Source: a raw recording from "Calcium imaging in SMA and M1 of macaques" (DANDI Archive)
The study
The authors image calcium in projection neurons in deep layers of the supplementary motor area (SMA) and primary motor cortex (M1) of four rhesus macaques, at rest or during arm reaching. They compare activity between conditions and test for synchrony and repeating sequences.

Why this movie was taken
It is one recording of many, from the rest condition, with no task or stimulus. Awake male macaque U, 4 years old, SMA. AAV-delivered GCaMP6f, mainly in projection neurons, brightens as calcium rises with firing. A head-mounted one-photon miniscope images through an implanted gradient-index lens. Left: raw fluorescence, mostly out-of-focus glow, fixed contrast. Right: same field, local dF/F with diffuse background removed, above each pixel's 25th percentile in this clip, fixed asinh scale from 0 (black) to +2.5% (white). Fine speckle is noise; tissue movement can outline vessels or steady spots. Imaged at 10 Hz, two raw frames averaged, so about 0.2 s per frame; 150 frames, 0 to 29.8 s. Pixels binned 4x4; axes swapped; the view may be rotated or mirrored; no motion or bleaching correction. Spatial scale not recorded. The excerpt was placed around one randomly chosen event in the authors' table; its time and position are not given, and the clip may look uneventful.

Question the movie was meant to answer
Do local spots of fluorescence change while the animal rests, and if so when, where, and separately or together?

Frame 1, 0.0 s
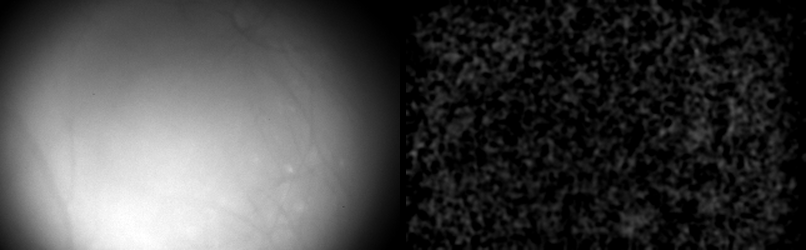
The tissue is supplementary motor area in an awake, resting macaque, a cortical region that helps prepare and sequence voluntary movements. Its deep-layer projection neurons carry GCaMP6f. When such a neuron fires, voltage-gated channels admit calcium, the indicator binds it and brightens within roughly a tenth of a second, then fades over several tenths of a second or longer as calcium is pumped out. Single spikes may be missed, so bursts are the likeliest events to appear. With no task or stimulus, any activity will be spontaneous, arising from recurrent cortical and thalamic input or perhaps from small unmonitored movements; the test is whether cells fire alone or together.

At this moment no neuron is convincingly active. The dF/F view holds low speckle with a few faint, diffuse patches, none compact or bright like a firing soma. Haemoglobin-filled vessels absorb light and cross the raw field as dark branching lines, densest on one side, where a few small bright points sit among them. These are probably indicator-filled somata or processes with high resting fluorescence, but steady brightness alone does not show firing. Faint streaks beside the vessels in dF/F fit slight tissue displacement or blood-volume change better than spiking. Silence here means only no detectable burst.

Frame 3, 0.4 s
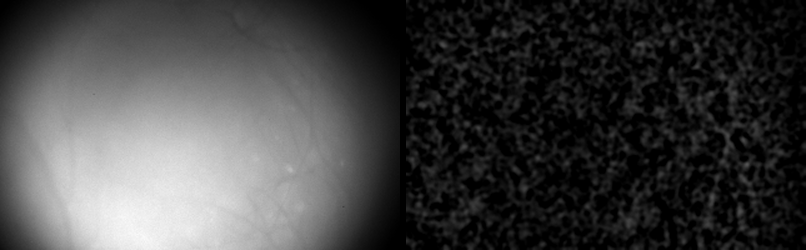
The projection neurons remain without a detectable burst through 0.4 s: no compact spot in dF/F rises and then holds from one frame to the next, as a GCaMP6f transient should, since its decay outlasts a single 0.2 s frame. The small bright points among the vessels keep their resting glow, so whatever they are, they are not adding measurable calcium.

What does change follows the vasculature. A faint forked line appears in dF/F at 0.4 s near a vessel branch point, while the diffuse patch near the vessels fades. A branching outline fits vessels shifting slightly against the glow, probably with pulse, breathing or a small head movement, better than firing. The other weak patch, by the field's edge, does not fade: it stays slightly raised through all three frames. It could be out-of-focus calcium in cells or neuropil, but it is too close to the speckle to tell this from blood-volume or motion effects.

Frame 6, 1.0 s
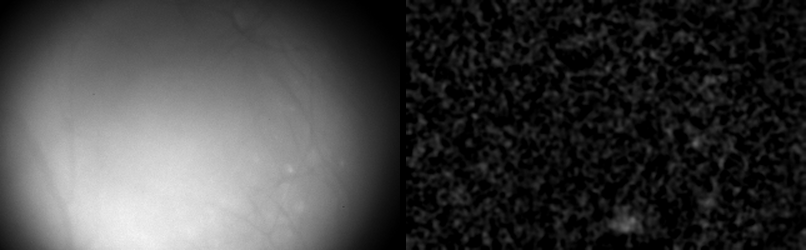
The projection-neuron population now shows its first credible candidate for calcium activity. A soft patch near the field's edge, just outside the densest vessels, is barely above speckle at 0.4 s, strengthens through 0.6 and 0.8 s, and is brightest, with a more concentrated core, at 1.0 s. Growth in one place over several frames is what accumulating calcium would produce. GCaMP6f responds faster than this to a brief burst, so the gradual rise probably reflects repeated spikes adding up. The patch is much broader than the small bright points, suggesting a defocused soma or several neighbouring cells and their neuropil. A local blood-volume change remains possible.

The vessels behave differently: oblique streaks appear along them at 0.6 s, one lengthens by 0.8 s, and they are mostly gone at 1.0 s while the patch keeps rising. That fits a transient tissue shift, so motion alone does not readily explain the patch. No second site clearly joins it; a small spot among the vessels at 1.0 s is too brief to judge.

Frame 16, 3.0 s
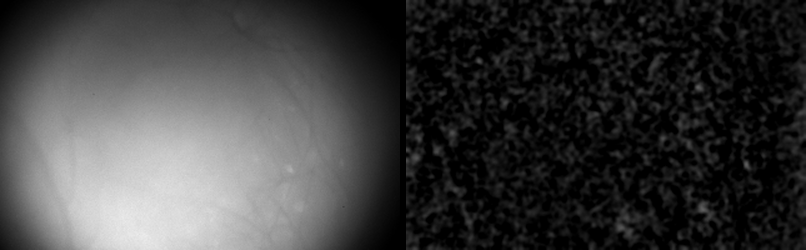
The active site near the field's edge completes a calcium-like event: its patch stays bright through 1.4 and 1.6 s, looks broader and softer at 2.0 s, then dims until only a trace remains at 3.0 s. Calcium entry probably outpaced extrusion until about 1.6 s, after which firing slackened and pumps cleared the load. A fall lasting over a second is slow for GCaMP6f after one brief burst, so spiking probably tapered off, or several defocused cells and their neuropil contributed. A slow blood-volume change is still possible.

Two compact spots among the vessels brighten as the patch wanes, one clearest at 2.4 to 2.6 s, the other intermittently from 1.6 s. Both coincide with small points of steady resting glow, so they could be neurons firing later than the patch. However, a distant vessel's outline also appears at 1.6 and 2.4 s, so tissue displacement may produce them. Synchrony is not established.

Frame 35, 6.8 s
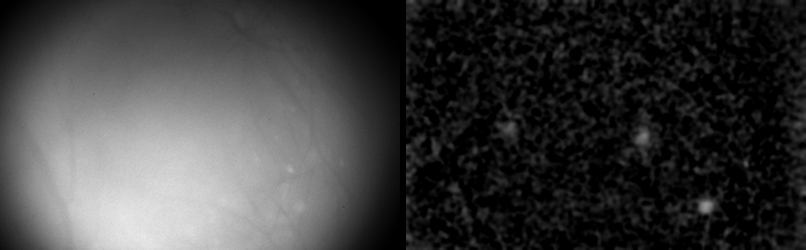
Individual projection neurons now appear to fire in separate but overlapping bursts. A cell well away from the dense vessels is barely raised at 3.0 s, bright at 3.6 s, and well down by 4.2 s, as expected when a short burst loads GCaMP6f and calcium is then cleared. It brightens again, more strongly, by 5.6 s and fades through 6.8 s, so it probably fires a second burst.

At one of the steady bright points among the vessels, calcium is weakly raised through 5.2 s, then jumps to a peak at 5.6 to 5.8 s and stays high to 6.8 s. This compact signal, without matching vessel outlines, strengthens the earlier case for a firing neuron there over displacement. Its persistence while the first cell fades suggests renewed or prolonged spiking. The two cells rise together, within about a frame of each other, so shared input near 5.4 s is possible.

A third compact site, between them, begins at 6.4 s, as the first cell fades, and is at its brightest by 6.6 to 6.8 s. The first cell's earlier solo burst, this later start and the unequal time courses argue against one uniform population event. The original edge patch stays quiet.

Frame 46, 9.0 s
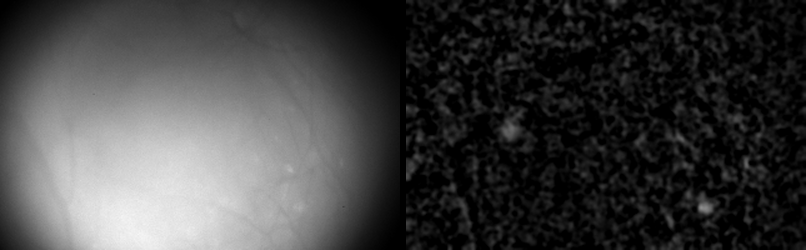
The first projection neuron, far from the dense vessels, probably fires a third burst while its neighbours follow their own courses. Its calcium falls most of the way to baseline by 7.6 s, rises from 7.8 s, peaks at 8.2 to 8.4 s and is fading by 9.0 s. This fast rise and slower fall fit rapid calcium entry followed by extrusion. Its bursts near 3.6, 5.6 and 8.2 s are irregularly spaced, and three are too few to establish a rhythm.

The intermediate site, brightest at 6.6 to 6.8 s, declines smoothly, halving in about 1.4 s, and is close to speckle by 9.0 s, with no rebound when the first cell fires. This looks like one short burst, cleared more slowly than in the first cell, whose second burst halved in about 1.0 s.

The neuron among the vessels stays bright until about 8.2 s, then weakens. A level signal lasting over a second is not simple decay, so spiking was probably sustained before slackening. The other bright resting point nearby does not brighten with it, which argues against displacement, although vessel streaks at 9.0 s suggest some movement. Activity overlaps without a shared onset.

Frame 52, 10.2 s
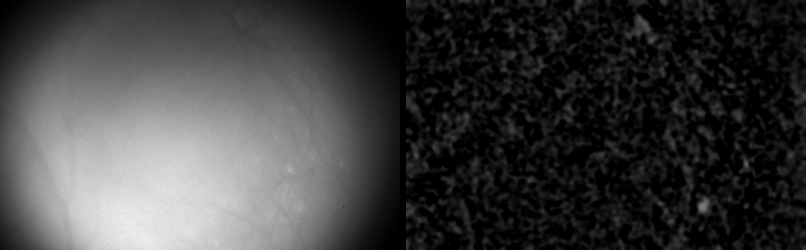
The first projection neuron is clearing the calcium from its third burst without firing again. Its signal declines smoothly from the 8.2 to 8.4 s peak, halving in about 1.1 s, and by 10.0 to 10.2 s only a faint trace remains. Its second burst decayed at nearly the same rate. Such repeatable decay fits this cell's own clearance of calcium better than trailing spikes, although GCaMP6f after one brief burst is often faster, and defocused neuropil may add a slow component.

The neuron among the vessels is also declining, but more slowly. Its signal falls by about a third between 8.0 and 9.6 s, then holds nearly level to 10.2 s. Since it fades more slowly than the first cell, some continued spiking is likely, though slower clearance in this cell would look similar. The separate courses again favour independent activity.

A tiny steady point nearby flickers throughout, and a distant vessel outline also persists, so slight displacement could explain that point. A soft patch at 10.2 s lies on a vessel fork at the field's edge; motion, blood volume or a starting calcium rise are all possible.

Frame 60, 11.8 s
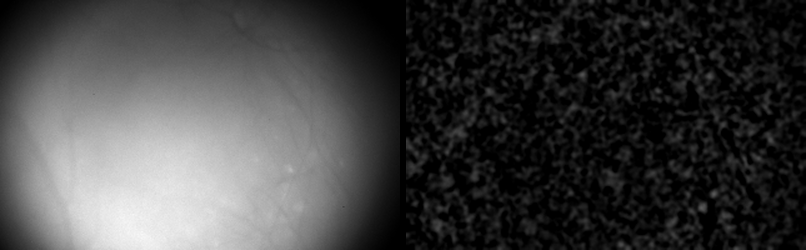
The neuron among the vessels is now the only projection neuron with clearly raised calcium, and it is steadily winding down. Its compact signal falls by almost half between 10.2 and 11.6 s, dims further at 11.8 s, and leaves only a trace. From about 8 s its decline has a half-time near 2.3 s, roughly twice as long as in the first neuron of the same field, so spiking probably tapered off rather than stopping at once, although this cell may simply clear calcium more slowly. Nearby vessels appear as dark lines at 11.6 to 11.8 s, so a small tissue shift may sharpen the last step. Whether firing has really stopped is not yet clear.

The intermediate site stays silent and the first neuron's residue sinks into speckle, so this cell's prolonged activity does not visibly recruit them.

The soft patch on the vessel fork at 10.2 s is gone by 10.4 s, which makes a starting calcium rise unlikely. The flickering point nearby stretches into a streak along its vessel at 11.6 s, favouring displacement there too.

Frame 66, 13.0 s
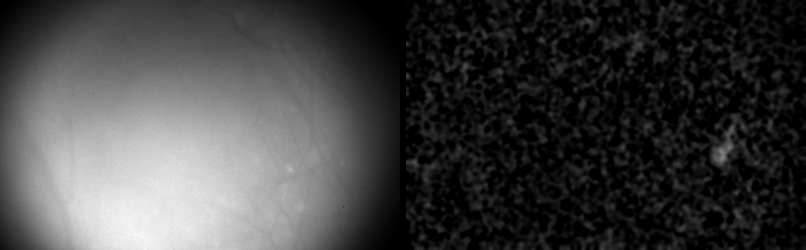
A new calcium-like event begins beside a vessel junction, at a site separate from the earlier neurons. Its signal is barely above speckle at 12.6 s, clearer at 12.8 s, and compact and bright at 13.0 s. A rise over two or three frames fits a neuron adding spikes in a burst. A tail follows the neighbouring vessel, which could be a defocused process, but vessel displacement might also contribute; whether the signal persists and decays will help decide.

The long-active neuron among the vessels has stopped firing detectably. Its slow decline ends near baseline at 12.0 s, with only a weak spot at about 12.4 to 12.6 s and none by 13.0 s. The new site rises as it goes quiet, but one such handover does not show a sequence.

A soft oblique patch near an edge vessel lasts from 12.2 to 12.8 s, then weakens. Its shifting outline leaves neuropil calcium, blood volume and motion unresolved.

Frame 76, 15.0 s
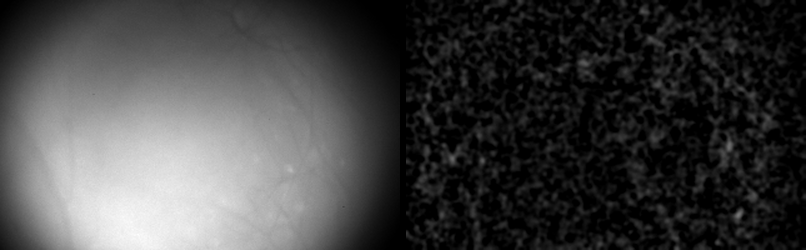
The neuron beside the vessel junction completes its calcium event, which strengthens the case for a real burst. Its signal peaks at 13.2 s, is broken and spread at 13.4 s, compact again at 13.6 s, then fades through 14.0 and 14.6 s to a weak, elongated trace at 15.0 s. A return to the same place followed by a decline with a half-time of about a second fits calcium being cleared after a burst. However, a vessel streak appears elsewhere at 13.4 s and calcium cannot fall and recover so far within 0.4 s, so the dip there is probably tissue displacement rather than a pause in firing. The tail seen at 13.0 s is gone at 13.6 s while the core stays bright, which makes a vessel shift likelier than a filled process.

The earlier active neurons show no convincing rebound, so this cell appears to fire alone. A small spot near an edge vessel, faint at 14.0 s and sharper at 15.0 s, lies within a streak at 14.6 s; displacement is likelier than spiking.

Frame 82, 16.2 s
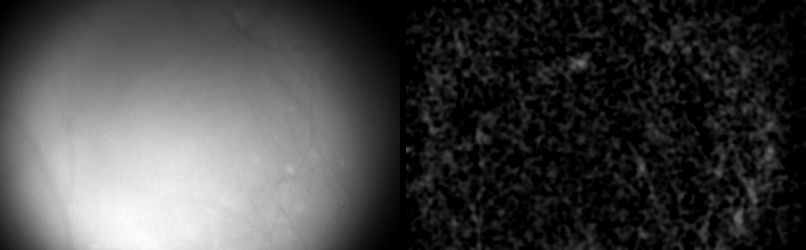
The clearest new candidate for neuronal activity is a small spot between the vessel-junction neuron and the middle of the field. It rises within a frame or two to a peak at 15.2 s, then weakens unevenly but stays above speckle in one place to about 16.4 s. A sharp start and a decline of a second or more fit a short burst in one neuron. It sits at the head of a vessel streak at 15.4 s, so displacement may contribute, but a shift alone would not readily hold it through frames in which the streak is absent.

A soft patch in the dimmer part of the field, faint at 15.0 s, elongated at 15.4 to 15.8 s and more concentrated at 16.2 s, is weaker evidence. Its curved outline follows a broad, faint vessel that crosses that region, and other vessel outlines are strengthening at the same time, so tissue movement or blood volume explains it more readily than spiking.

The neuron beside the vessel junction shows no clear second burst. Its residual signal fluctuates, becomes forked at 15.8 s, is compact again at 16.0 s and is nearly lost by 16.2 s. Vessel outlines appear on both sides of the field between 15.6 and 16.0 s, so movement probably shapes much of this.

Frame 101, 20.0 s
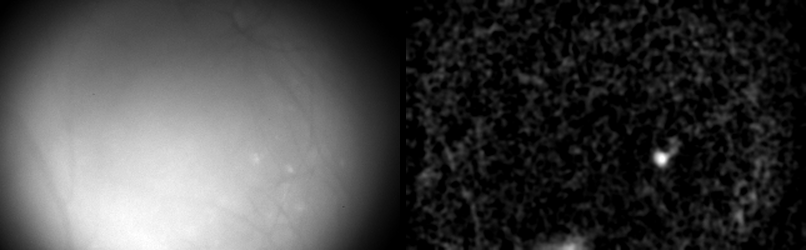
A projection neuron at the inner margin of the vessel network has just fired what is probably a strong burst. Its soma is indistinguishable from speckle at 19.4 s, starts to rise at 19.6 s, is compact and bright at 19.8 s, and by 20.0 s stands out in raw fluorescence. Such a rapid rise fits many closely spaced spikes opening calcium channels faster than pumps can clear the load. Vessel outlines do not strengthen with it, so displacement is unlikely. A short, weaker extension may be a proximal dendrite or a neighbouring cell; one frame cannot decide.

A separate, broad patch at the field's edge emerges at about 17.0 s, is clear by 18.0 s and keeps brightening to about 20.0 s. Sustained calcium in defocused neurons or neuropil is plausible, though so slow a climb, alongside a rise in the general glow, leaves blood volume or edge motion possible. It begins more than two seconds before the neuron's burst, so the two share no onset.

The patch in the dimmer part of the field at 16.2 s is lost by 16.8 s without a resolved decay, which weakens its case as a burst. Streaks along edge vessels keep fluctuating, consistent with movement.

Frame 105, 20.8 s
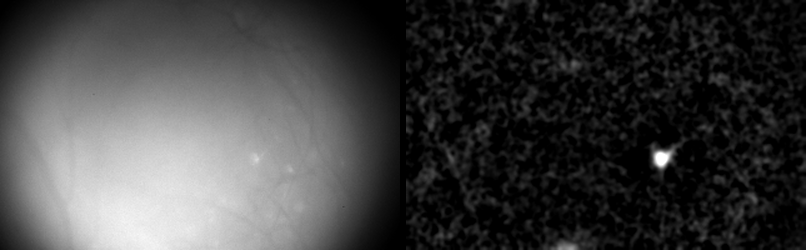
The projection neuron at the inner margin of the vessels reaches the peak of its burst, and its calcium signal now outlines part of a dendritic tree. The dF/F display is saturated over the soma, but raw fluorescence shows the true course: the soma climbs to nearly 7% above its surroundings at 20.4 to 20.6 s and is already falling at 20.8 s. Calcium entry therefore outpaced extrusion for about 0.8 to 1.0 s from its start near 19.6 s, and dense firing probably slackened soon after 20.6 s.

The short extension seen at 20.0 s is probably this cell's own dendrite, rather than a neighbouring cell. From 20.2 to 20.6 s it stays joined to the soma and tapers away in one direction, perhaps as an apical dendrite loaded by back-propagating spikes. By 20.8 s its far part sinks toward the noise while the soma stays bright, as expected if a thin process, with more membrane per volume, clears calcium sooner; noise could also hide it.

The other bright resting point nearby does not brighten, again arguing against displacement. The edge patch stops rising and dims slightly by 20.8 s, without following this burst. A faint patch in the dimmer area at 20.6 to 20.8 s is too weak to call.

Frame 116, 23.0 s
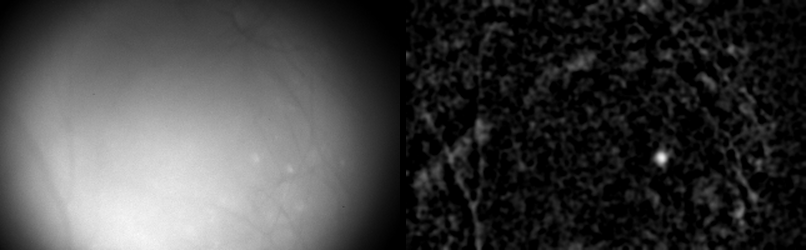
The projection neuron at the inner margin of the vessels is winding down its burst, with calcium extrusion now outpacing entry. Although part of the soma is still at the dF/F display ceiling at 21.2 s, its raw signal has been falling since about 20.6 s, smoothly and with a half-time near 1.5 s, to a small, round spot at 23.0 s. That is slow for GCaMP6f after firing stops abruptly, but earlier, much weaker events here also took 1.0 to 1.7 s to halve, so slow clearance in these cells may account for much of it, with tapering spikes adding to it.

The dendrite is still visible at 21.2 s, but between 20.8 and 21.4 s its signal averages only about a third of its level at 20.0 to 20.6 s, while the soma's average hardly differs. It shortens further and is essentially gone by 23.0 s. This supports faster clearance or earlier loss of input in the thin process, rather than simple loss in noise.

The edge patch fades throughout and is near speckle by 23.0 s, with a half-time of about 1.4 s. Vessel outlines strengthen on both sides alongside broad, soft streaks, including one along the faint vessel in the dimmer area, so tissue displacement or blood-volume change explains those better than a population burst.

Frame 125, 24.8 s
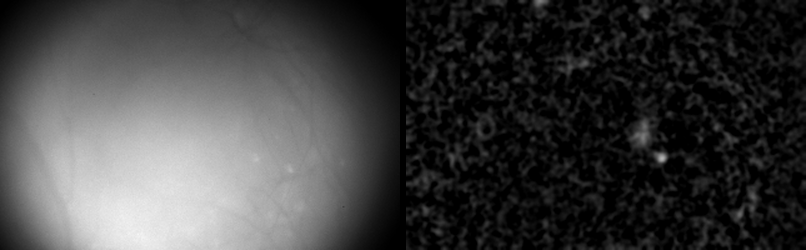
A second calcium source is starting right beside the inner-margin neuron, on the side away from the vessels. Its broad, soft patch is absent at 24.4 s, faint at 24.6 s and clear at 24.8 s. It occupies the place where the intermediate site fired near 6.6 s, so the same neuron, or small defocused group, is probably firing again after about eighteen seconds. It is separate from the soma, which does not brighten with it, so renewed firing of that cell does not explain it; decay must confirm the burst.

The inner-margin neuron itself is still clearing calcium. Its compact soma falls by almost half between 23.0 and 24.8 s, more slowly than in the first two seconds after its peak. The decline is smooth, without steps. That fits slow removal of a large calcium load, though low-rate spiking could also hold it up. The dendrite does not convincingly refill.

Vessel outlines and the soft streaks weaken from about 23.0 s while the soma remains bright, which supports a tissue shift or blood-volume change there and argues against displacement causing the new patch.

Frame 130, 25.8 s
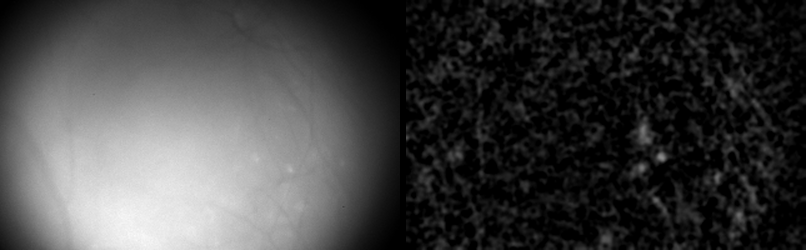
The source beside the inner-margin soma, in the place that was active near 6.6 s, now completes a convincing burst. Its broad patch peaks at 25.0 s with a concentrated core, then fades gradually through 25.8 s without returning to baseline. A quick rise and slower fall in one place fit spiking followed by calcium extrusion, and the event is stronger than the one near 6.6 s. Its soft edges suggest a cell out of focus, and a tapering extension at 25.2 to 25.4 s, weaker afterwards, may be a dendrite briefly loaded with calcium.

The inner-margin soma keeps dimming and does not rise with its neighbour, so the two probably fire separately.

A third spot appears close to both within a single frame at 25.6 s and holds at 25.8 s. It lies where the small spot was seen at 15.2 s, so one neuron has probably fired twice there. Vessel outlines are present, but they were equally strong for several seconds before without any signal at this spot, so displacement is a poor explanation. The three onsets, near 19.6, 24.6 and 25.6 s, are staggered, and the third site was active at 15.2 s without the other two. Shared local input is possible, but this does not show a fixed sequence.

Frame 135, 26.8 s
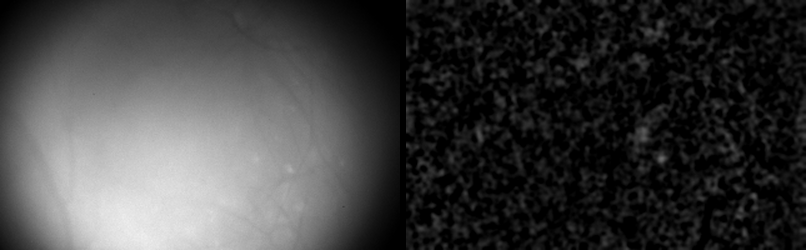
The local cluster of active neurons is winding down, with calcium extrusion outpacing entry at all three sites, each at its own pace. The third spot, which appeared at 25.6 s, holds through 26.2 s, weakens at 26.4 s and is barely above speckle by 26.8 s. A signal lasting about a second fits a short, weak burst. It fades while vessel outlines strengthen, so displacement alone is a poorer explanation.

The neighbour's broad patch weakens unevenly but remains visible at 26.8 s, having lost about half of its 25.0 s peak in roughly 1.5 s, much as it did after its event near 6.6 s. Such repeatable slow decay fits this source's own clearance, or its defocused neuropil, better than chance trailing spikes. A faint curved extension at 26.8 s could be a process or noise. The first soma dims further without a clear rebound; its long tail could be slow clearance or low-rate firing.

Vessel outlines on both sides peak around 26.4 to 26.6 s, then weaken abruptly at 26.8 s. Such a sudden, field-wide change fits tissue displacement better than coordinated spiking.

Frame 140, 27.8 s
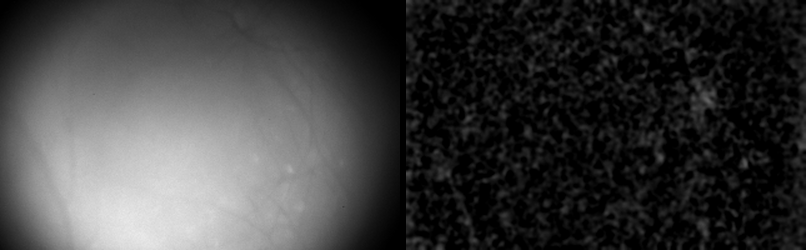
A new calcium source is probably starting beside one of the long vessels, away from the earlier cluster. Its broad patch is barely above speckle at 27.4 s, clearer but uneven at 27.6 s, and has a more concentrated core at 27.8 s. Growth over three frames fits repeated spikes loading calcium into a defocused neuron or several cells and their neuropil. The vessel runs close by and outlines reappear elsewhere from 27.2 s, so displacement or blood volume could contribute, although the patch is rounder than a vessel streak. Persistence and decay must decide.

The cluster is nearly quiet. The first soma holds until 27.2 s, then dims to a weak trace by 27.8 s, as expected if its trailing spikes have largely stopped. Its neighbour fades by 27.4 s; a faint return at 27.6 s is gone one frame later, too brief to call a burst. The new patch therefore rises as these cells fall silent, with no shared onset. A small spot at a steady bright point near the edge at 27.8 s is more likely displacement.

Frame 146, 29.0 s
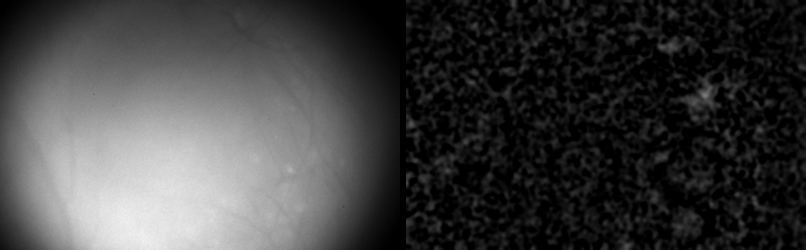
The calcium source beside the long vessel now looks like a sustained event, so the suspicion at 27.8 s is strengthened. Its patch stays in one place from 28.0 s onward, varies in shape, has its brightest core around 28.8 s and remains raised at 29.0 s. More than a second without clear decline implies continuing calcium entry, probably from repeated spikes in a defocused neuron, or several cells and their neuropil. It outlasts vessel outlines that come and go on the opposite side, which argues against displacement alone, but a slow blood-volume change is possible and no decay has yet been seen.

The inner-margin soma keeps a faint, nearly level residue through 29.0 s, less than a tenth of its peak, so its long event has almost ended. The small edge point persists to 28.2 s but stretches along its vessel by 28.6 s and is lost, favouring displacement. Two soft patches, one near a vessel beyond the active site and one amid the dense vessels, appear at 29.0 s; one frame cannot show whether they join it.

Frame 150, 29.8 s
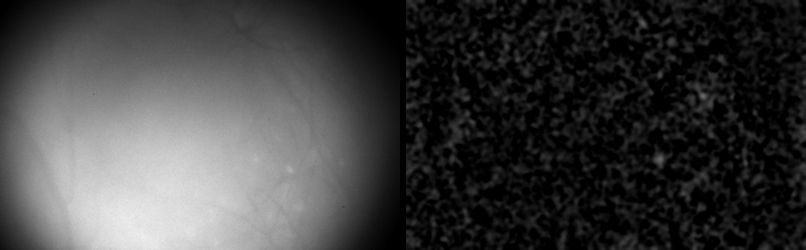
The inner-margin projection neuron probably fires a short, weak burst as the clip ends. Its compact signal strengthens at 29.2 s, peaks at 29.4 to 29.6 s at nearly twice its residue, and is dimmer by 29.8 s. It is at the soma that fired strongly near 20 s, so this looks like that cell firing again before the earlier load has fully cleared. Vessel outlines also return at 29.2 to 29.6 s, but stronger outlines between 17 and 19 s produced no signal at this soma, so displacement alone is unlikely. The clip ends before full decay.

The source beside the long vessel is now clearing calcium: its patch loosens after 29.2 s and leaves only a weak core at 29.8 s. That decay strengthens the case for spiking, though slow blood-volume change is not excluded. The soft patches of 29.0 s do not persist, so they did not join it.

Across the clip, resting SMA shows local, staggered, sometimes overlapping activity. Several sites fire more than once, but with different partners each time, so there is no convincing population-wide burst or repeating sequence.

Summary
In resting SMA, spiking opens calcium channels in projection neurons and GCaMP6f brightens. The signal fades as calcium is extruded, so it reports bursts better than single spikes. A broad edge patch rose first, peaking near 1.4 to 1.6 s. One neuron away from the dense vessels then probably fired bursts near 3.6, 5.6 and 8.2 s. A neuron among the vessels rose with its second burst, stayed high to about 8.4 s and declined until 12 s. A site between them fired near 6.6 s. A site beside a vessel junction peaked at 13.2 s and faded over two seconds, and a small spot fired at 15.2 s. A second edge patch climbed from 17 to 20 s. The strongest event came from a soma at the inner vessel margin: rising from 19.6 s, at its peak at 20.4 to 20.6 s, and still faintly raised at 29 s. Beside it, the site from 6.6 s fired again from 24.6 s, and the spot from 15.2 s again at 25.6 s. A patch beside a long vessel was raised from 27.6 to 29.2 s, and the inner-margin soma probably fired again near 29.4 s. Vessel outlines came and went throughout, probably from tissue displacement or blood volume.

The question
The movie answers this partly. Local fluorescence clearly changes at rest. The best evidence is the first neuron's rises at 3.6, 5.6 and 8.2 s, and the inner-margin soma from 19.8 s, bright even in raw fluorescence. Sites are scattered and mostly start separately, though their signals overlap. The clearest exception is near 5.4 s, when two distant cells rose within about a frame of each other, so occasional shared input remains possible; the first cell's other two bursts had no such partner. Several sites fired more than once: the first neuron, the intermediate site (6.6 and 24.8 s), the small spot (15.2 and 25.6 s) and probably the inner-margin soma. Their partners changed each time. I saw no convincing population burst or repeating sequence, but thirty seconds and few events cannot exclude either. Broad patches and vessel-side spots remain uncertain because of movement and blood volume; one streak in the dimmer area follows a vessel and is probably not neuronal.

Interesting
First, decays are slow for GCaMP6f but repeatable: the first neuron's last two bursts each halved in about 1.0 s, the intermediate site's two events in 1.4 and 1.5 s, and the inner-margin soma in 1.5 s at first and 2.5 s later. Similar values within a site suggest slow calcium clearance or indicator buffering more than chance trailing spikes. The neuron among the vessels, level at about 7 to 8.4 s and then halving in 2.3 s, better fits prolonged firing. I am confident of the times, less of the cause. Deconvolution with simultaneous electrophysiology would separate them.

Second, a tapering extension of the inner-margin soma fell to about a third of its signal by 20.8 to 21.4 s, while the soma's average hardly differed. It may be a dendrite loaded by back-propagating spikes that clears sooner. I am moderately confident that it is a process and that it faded first; the mechanism is a guess. Two-photon imaging could compare the decays.

Third, three close sites became active in turn, near 19.6, 24.6 and 25.6 s. Two of them had fired earlier at 6.6 and 15.2 s without the others, which argues against a fixed chain. Local excitation or shared input might still link them, but chance is equally plausible and my confidence is low. Longer recordings tested against time-shuffled onsets, with body-movement tracking, would decide.

